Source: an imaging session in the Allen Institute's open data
# In a resting mouse, visual cortex is more active when a grating is skipped than when it appears

Partway through this experiment the mouse stopped running and sat for almost twelve minutes while its pupil shrank to half its running width. The screen went on flashing the same grating, with occasional exceptions, and the cortex began to treat those exceptions differently. A skipped grating, which lowered average activity during running, now roughly doubled it. An odd grating was followed by a brief collapse of activity in the deepest cells and then a rebound across two cortical areas.

Either event could pass for a signal of surprise. Here they break down into several processes, carried by different cells and strongly dependent on the animal's state. All measurements come from one session in one mouse.

## The circuit and the experiment

Primary visual cortex (V1) receives the eye's signals through the thalamus and exchanges them with its neighbour, the lateromedial area (LM). One theory holds that these areas learn what usually happens and signal departures from it. Omissions are an attractive test, because a response to a blank screen seems to require an expectation.

The mouse, a three-month-old male, was head-fixed on a running disc and had no task. Its earlier experience of these gratings is unknown. Excitatory and inhibitory neurons alike carried a fast calcium indicator concentrated in the cell body. The microscope followed 1,421 cells, 693 in V1 and 728 in LM, about 9.5 times a second for 73 minutes. They lay near 65, 185, 300 and 400 µm deep, which roughly spans layer 1 to the top of layer 5. Activity is given as percent change in fluorescence (ΔF/F), and differences as percentage points.

In the 27-minute **oddball block**, one drifting grating, the standard, appeared for 0.37 s every 0.70 s, with grey in between. Four exceptions each filled 1.5% of the slots: a grating turned by 45°, one turned by 90°, a motionless one (together, the deviants), and an omission. **Mixed blocks** before and after kept the rhythm but shuffled 14 directions, motionless gratings and blanks, so that no picture was the usual one. A **gapless block** dropped the grey intervals, and an **irregular block** showed the standard after unpredictable gaps. A playback of prerecorded grating motion (not considered here), a noise movie and small patches for mapping receptive fields came last.

Below, "still" means not running. "Quiet" means still with the pupil under about 70% of its running width.

## 1. Running reverses the average response to an omission

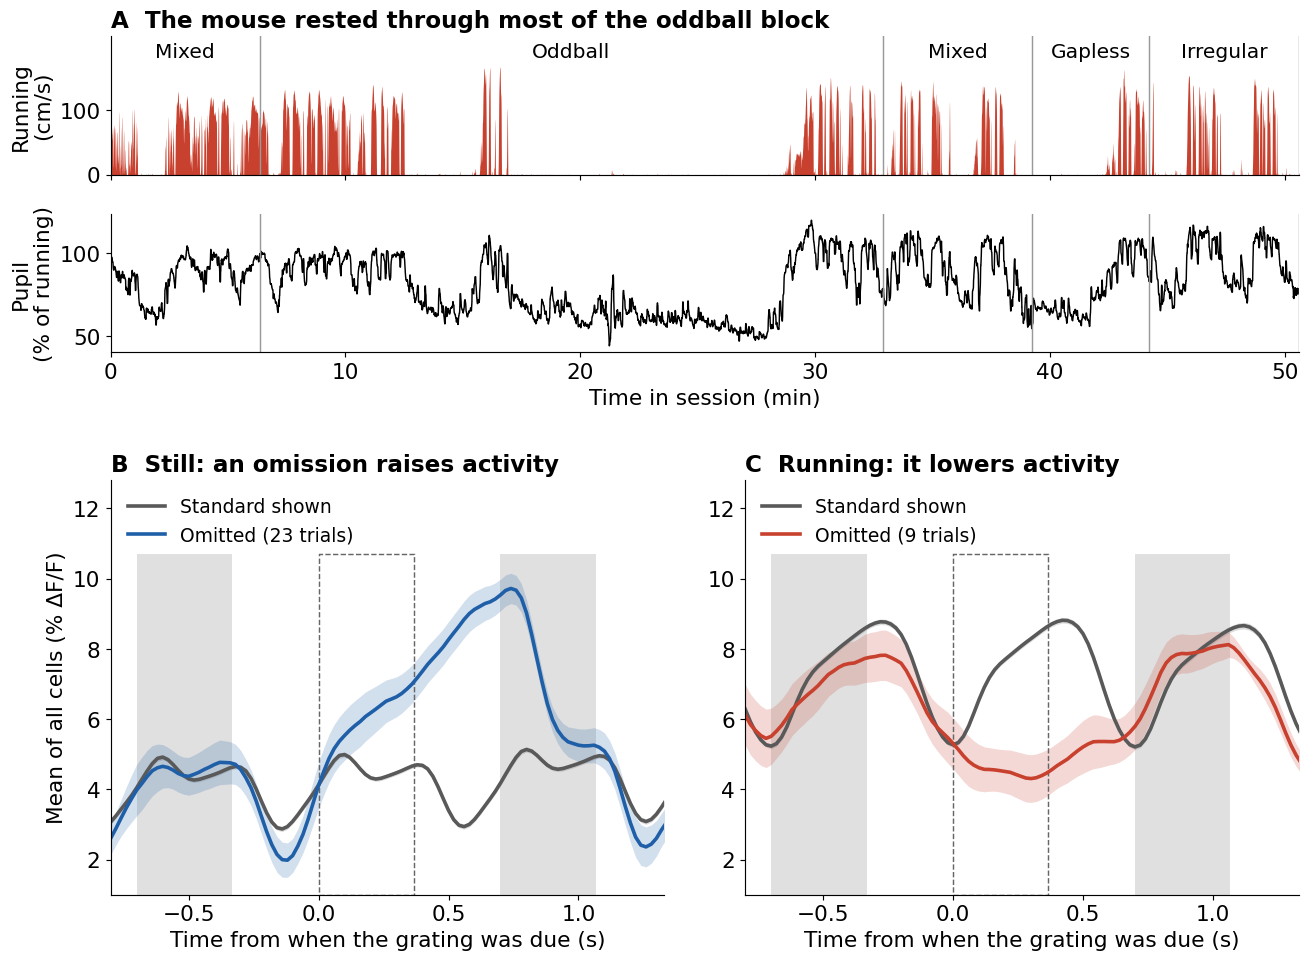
*Grey bars mark gratings and the dashed box marks the omitted one. Bands show standard errors across trials. The wheel's speeds read unusually high and serve only to tell running from stillness.*

In the still mouse, mean activity reached 8.4% late in an omission, 0.35 to 0.7 s after the grating was due. It was 3.9% at the same moment of an ordinary cycle, and only 4.5% while the standard was on the screen. Activity exceeded the ordinary level on 22 of 23 omissions. Some 27% of cells took part, while 14% became less active. LM at 300 µm contributed most, with 40% of its cells rising against 20% at that depth in V1.

During running the sign flipped. Activity was 5.1% in an omission against 7.4% in an ordinary cycle, and it was lower on eight of nine trials. The mixed blocks showed the same reversal: blanks raised activity on 22 of 27 still trials and lowered it on 35 of 37 running trials. The reversal therefore needs no usual picture.

The cortex did not fill in the missing image. The 90 cells that preferred the standard's direction averaged 14% when it appeared and under 3% when it was left out.

The likely explanation is that a full-screen grating both excites a few cells and suppresses many. Running is known to strengthen visual responses, and here it raised activity during gratings 1.5 to 2.3 times, depending on area and depth. Removing a grating from the running cortex would then mainly remove excitation. Removing it from the resting cortex would mainly lift suppression. Consistent with such a balance, the suppressed cells described next still rose in running omissions, to 17% against an ordinary 7%, but were outweighed.

## 2. One cell in six climbs through any gap

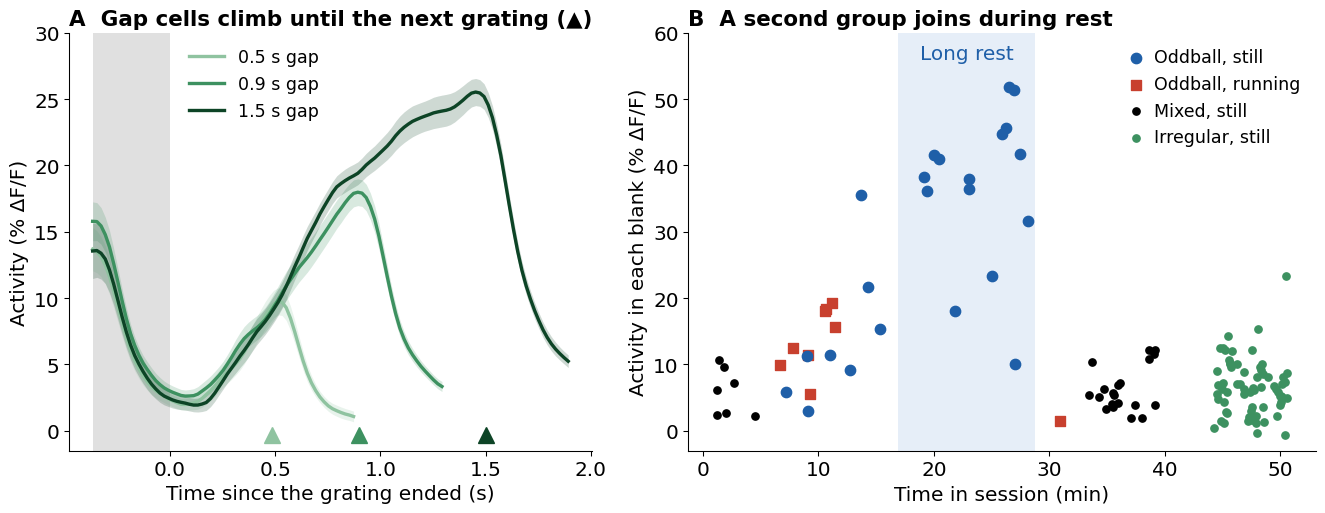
*A: gap cells in the irregular block, with the mouse still. B: the group described in the next section. Each dot is one blank, measured in cells chosen without that trial.*

Some 247 cells (17%) were pushed down by the grating and recovered steadily once it ended. In the irregular block these "gap cells" reached a low of 2% just after a grating and climbed to 25% over a gap of 1.5 s. They followed the same path whatever the gap's length, until the next grating cut them off. Their share grew with depth, from 7% of the shallowest cells to 25% of the deepest.

In the oddball block they began this climb in every grey interval, and an omission let it continue. With the mouse still they reached 24% by the end of an omission, compared with 19% in the mixed blocks and 21% after an equally long irregular gap. Most of the climb therefore needs no predictable sequence. Different cells recovered at different speeds, mostly reaching half height between 0.28 and 0.73 s after the grating ended. Their order repeated across separate sets of omissions (rank correlation 0.55), though only weakly between blocks (0.28).

Such recovery can make the cortex look as if it anticipates. Among 848 cells that followed the standard's rhythm reliably, 49% peaked between 50 ms before and 125 ms after grating onset in the quiet mouse. Only 17% did so during running. Most of that early rise was complete by the time the grating appeared, and it also occurred when the grating was omitted.

Recovery from inhibition is the simplest mechanism, and other work agrees. Nitzan and Buzsáki (2025) found that firing in visual cortex ramps straight through an omitted image. Huang and colleagues (2026) found similar ramps in mice that had only experienced random intervals.

The oddball block did give gap cells a small head start. At the moment a grating was due, they stood at 8% there and 5% in the irregular block. Quietness does not explain this, because the head start was just as large with a wide pupil. Nor does rhythm alone, because the equally rhythmic mixed blocks also gave 5%. Long repetition of one grating may weaken the suppression it causes.

## 3. A second group answers omissions mainly in the repetitive sequence

Simple recovery does not explain everything. Ninety-five cells (7%) were more active in oddball omissions than in blanks of either the mixed or the irregular block. Only 18 of them were gap cells, and 56 other cells showed the opposite preference. In the still mouse, this second group averaged 29% in oddball omissions, against 6% in mixed blanks and 7% in irregular gaps.

The response was small at first. It averaged 8% over the first five still omissions and 37% over the 15 that fell in the long rest. It rose smoothly for about 0.7 s, until the next grating arrived. A small pupil was not sufficient: at similar pupil sizes, the group gave 28% in the oddball block and 7% in the mixed blocks.

Three things changed together as the response grew. It tracked time in the block (rank correlation 0.64), pupil size (−0.70) and time since the last rapid eye movement (0.69). The one omission that came after the mouse resumed running produced just 1%, despite some 2,000 preceding standards. That argues against learning alone, but it is a single trial. Against an account based on rest alone, early running omissions gave 14%, twice as much as running blanks in the mixed blocks.

The group was not specific to blanks. About half of its cells also answered the motionless deviant, against a fifth of other cells. While that grating was on the screen the group averaged 13% in the still mouse, compared with 3% for the standard and 8% for the same motionless grating in the mixed blocks.

These cells are the session's best candidates for signalling a broken expectation. My guess is a plainer one. Many seconds of the same drifting pattern on a motionless eye may build up an aftereffect, which a long blank or a halted grating then exposes. A literal afterimage should favour cells tuned to the standard's orientation, however, and it did not: 25 of the group preferred orientations near the standard and 27 preferred orientations near the perpendicular. The mechanism remains open.

## 4. In the quiet cortex, a deviant ends in a deep collapse and a widespread rebound

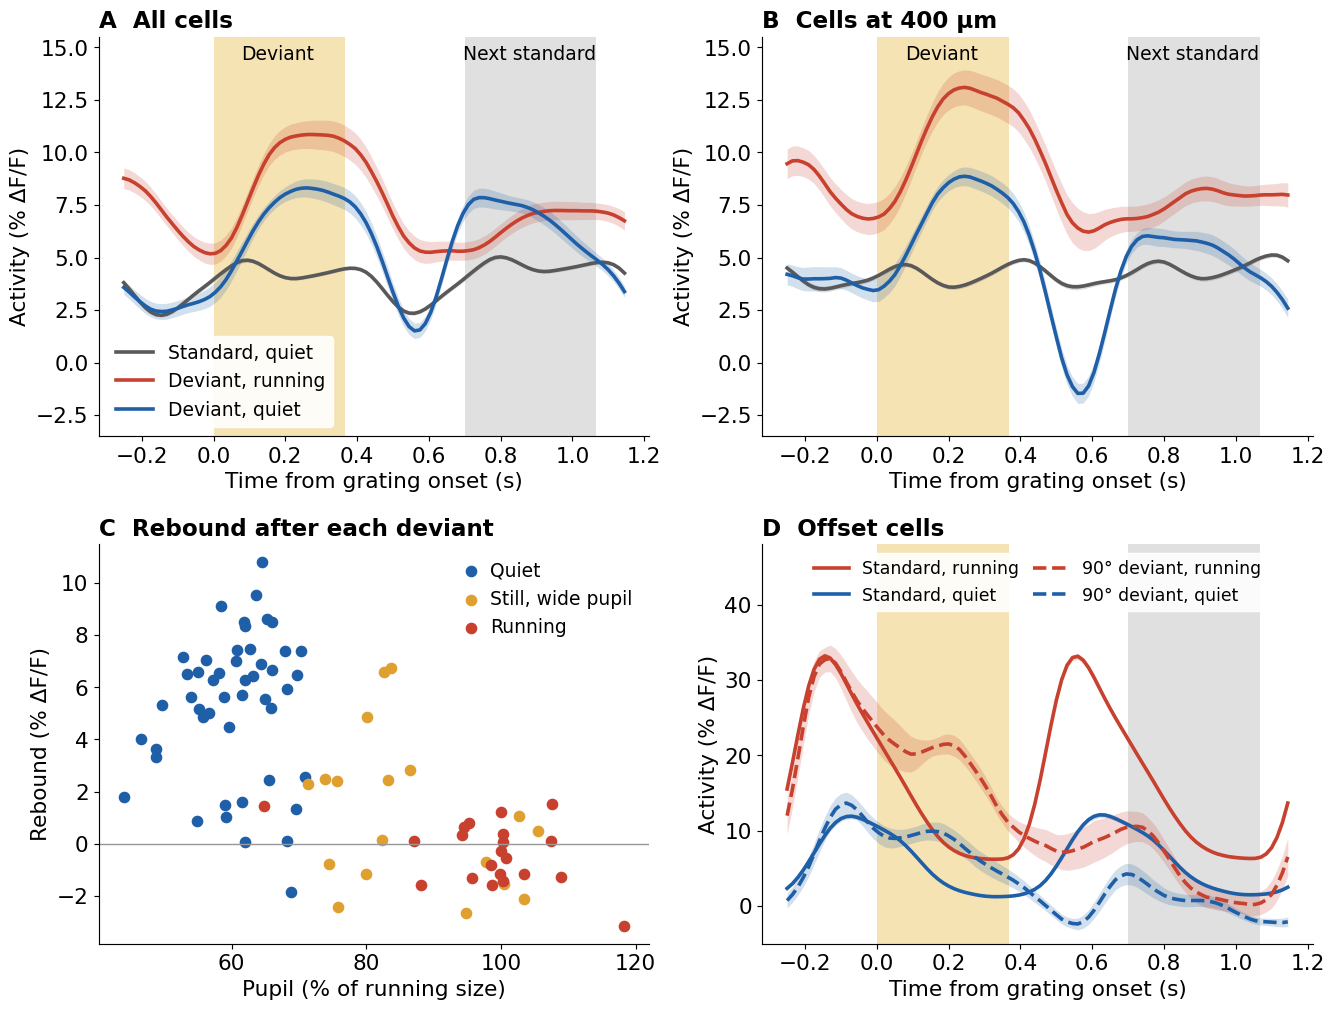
*Yellow marks the deviant, or the standard shown in its place. Rebound is the rise in mean activity from 0.55 to 0.70 s after onset. Panel D belongs to the next section.*

In the quiet mouse, deviants lifted mean activity to about 8%. It then fell to 1.5% at 0.56 s, two tenths of a second after the grating ended, and was back above 7% by 0.70 s. The next grating was only just appearing, so it cannot have driven the rise. All eight imaged planes in V1 and LM reached their lows within about 40 ms of one another.

Activity dipped at that moment after standards too, to about 2%, and only at 400 µm did the fall go far beyond this ordinary dip. Those cells held near 4% throughout ordinary cycles but dropped to −1.5%, below their usual baseline, which suggests that their ongoing firing paused.

The rebound averaged 5.3 points and was positive after 47 of 48 quiet deviants. It was 1.6 points after standards, and 1.5 after the same deviant gratings in quiet stretches of the mixed blocks, where they drove only about half as much activity. It shrank to 1.2 when the mouse was still with a wide pupil, and it was absent during running. It also all but disappeared when the mouse roused late in the block, so it follows state more than accumulated exposure. The wheel was nearly motionless during these events, and the rebound remained after removing all the glow from surrounding tissue.

A quarter of all cells joined the rebound, including 42% of the deepest. It was less specific than the visual response before it. Patterns of activity across cells correlated at 0.33 to 0.45 between the rebounds after different deviants, compared with 0.09 to 0.28 during the deviants themselves.

The quiet cortex seems primed for collective events. Even among standards, V1's moment-to-moment fluctuations were twice as large as during running, and more closely shared with LM (correlation 0.71 against 0.50). Electrical recordings have shown that visual stimuli can trigger 3–5 Hz oscillations in mouse V1 (Einstein and colleagues, 2017). Such rhythms have been tied to the loop between thalamus and cortex (Nestvogel and McCormick, 2022). The 0.15 s from trough to peak here fits half a cycle, so a strong volley may set that loop ringing.

This identification is a guess, since the imaging was slow and the next grating interrupted any further cycles. There are also differences. Gao, Lim and Chubykin (2021) link 5 Hz oscillations mainly to familiar stimuli and only secondarily to state. Here the rare stimulus was the better trigger, and state was decisive.

## 5. Offset cells mark the end of a grating and falter after the 90° deviant

Fifty cells (3.5%) responded when the standard disappeared, without responding to its arrival. They peaked about 0.19 s after it ended. Half lay at 400 µm, where they made up 7% of cells, against 2% above. Their dependence on state was opposite to the rebound's: around their peak they averaged 28% after standards during running and 9% in the quiet mouse.

They did not signal oddball omissions, in which nothing disappears from the screen. In the gapless block, however, a blank does end a grating. There, 25 of the 50 responded, against 5% of other cells. The same neuron can thus look like an omission detector in one sequence and ignore omissions in another.

Part of their weak response after the 90° deviant in panel D reflects a preference for the standard's orientation. Unexpectedly, context mattered too. During running they averaged 20% after a 90° grating in the mixed blocks, but only 8% when that grating was a deviant (eight trials). The drop was smaller and uncertain for the 45° grating, from 21% to 14%, and absent for the motionless one. Quiet trials pointed the same way, less certainly.

Strong activity evoked by a turned grating may recruit inhibition that outlasts it and cancels the offset response. If so, such deviants are followed by suppression in both states, and only the quiet cortex rebounds from it.

## 6. The 90° deviant gains a similar amount at every depth

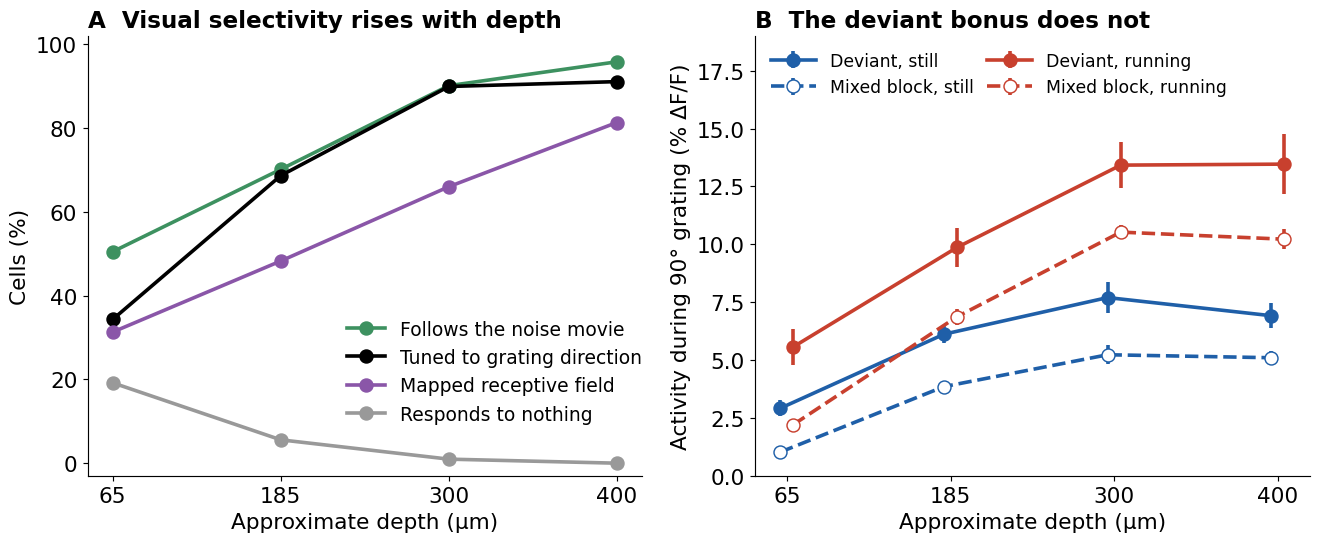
*V1 and LM are pooled. Panel A belongs to the next section. In B, the bonus is the distance between the solid and dashed lines of one colour.*

The familiar oddball result was present. Cells preferring the 45° or 90° grating were 35% and 43% more active when it was a deviant than in the mixed blocks, with the mouse still. During running the gains were 17% and 33%, and in quiet trials alone both exceeded 60%. Cells preferring the standard were 36% less active in the oddball block when still, and 18% less when running. The motionless deviant was an exception, gaining 31% in the still mouse and nothing during running.

Behaviour nearly hid these gains. The mouse ran on 56% of mixed trials but only 29% of oddball trials. With states pooled, the whole population's activity during deviants was only 7 to 15% higher, within trial-to-trial variation.

The 90° deviant added about two points at every depth in the still mouse, and about three during running. The 45° deviant added nearly as much in the still mouse but had no clear effect on the population average during running.

An even bonus matters most near the surface, where cells barely responded to the 90° grating in the mixed blocks. Their activity rose from 1.0% to 2.9% when still and from 2.2% to 5.6% when running. Five of these 99 cells supplied nearly half of the increase. Only about a third of the 99 were bright, and some of the rest may be out-of-focus cells from below layer 1.

Layer 1 neurons are known to be inhibitory and to sit among feedback axons from other areas, so they could be receiving a broadcast signal about context. Weaker adaptation could also produce the bonus, because the mixed blocks contain many gratings similar to each deviant and the oddball block contains few.

## 7. Almost every deep cell is visual, but large events are rare

From the shallowest to the deepest planes, the share of cells tuned to grating orientation or direction rose through 34%, 69%, 90% and 91%. The share with a mappable receptive field rose from 31% to 81%, and the share following the noise movie from 51% to 96%. The gradient in tuning persisted among cells of similar signal quality. Tuned responses were evident by about 70 to 90 ms at all three lower depths in both areas, too close together for this imaging to order with confidence.

Only 50 cells (3.5%) responded to none of the gratings, patches or movie. Forty-five lay in the upper two depths and none at 400 µm. They were dim and produced about one large calcium event every ten minutes, so they look like nearly silent or poorly seen cells more than cells busy with something else.

Widespread selectivity went with sparse activity. The median cell produced 2.7 large events a minute, meaning sustained transients over four times its noise; counting the briefest peaks would more than double that rate. A typical event was about 74% in size and 0.37 s wide. The most active tenth of cells produced 35% of them. A single grating evoked a large rise in about 3% of cells, and a typical tuned cell gave one on only a tenth of its preferred gratings. Weaker firing goes uncounted in these figures.

The depth gradient fits the established picture of strong thalamic drive to the middle layers and sparser firing above them. Full-screen gratings may exaggerate it by suppressing superficial cells through their receptive-field surrounds.

## What this session suggests

Three groups of cells responded to "nothing" in this cortex. Gap cells recovered whenever gratings stayed away, offset cells marked a grating's disappearance, and a further group emerged during prolonged repetition and rest. Only the last needed the repetitive sequence. It also answered a halted grating, and its response may be an aftereffect.

The extra response to a turned grating survived changes of state in the cells that preferred it. The sign of the average omission response, and the rebound after a deviant, did not. Because this mouse took its longest rest in the middle of the oddball block, rest, steady gaze and exposure cannot be fully separated. An animal that rested through a mixed block and ran through the oddball block would help tell them apart.

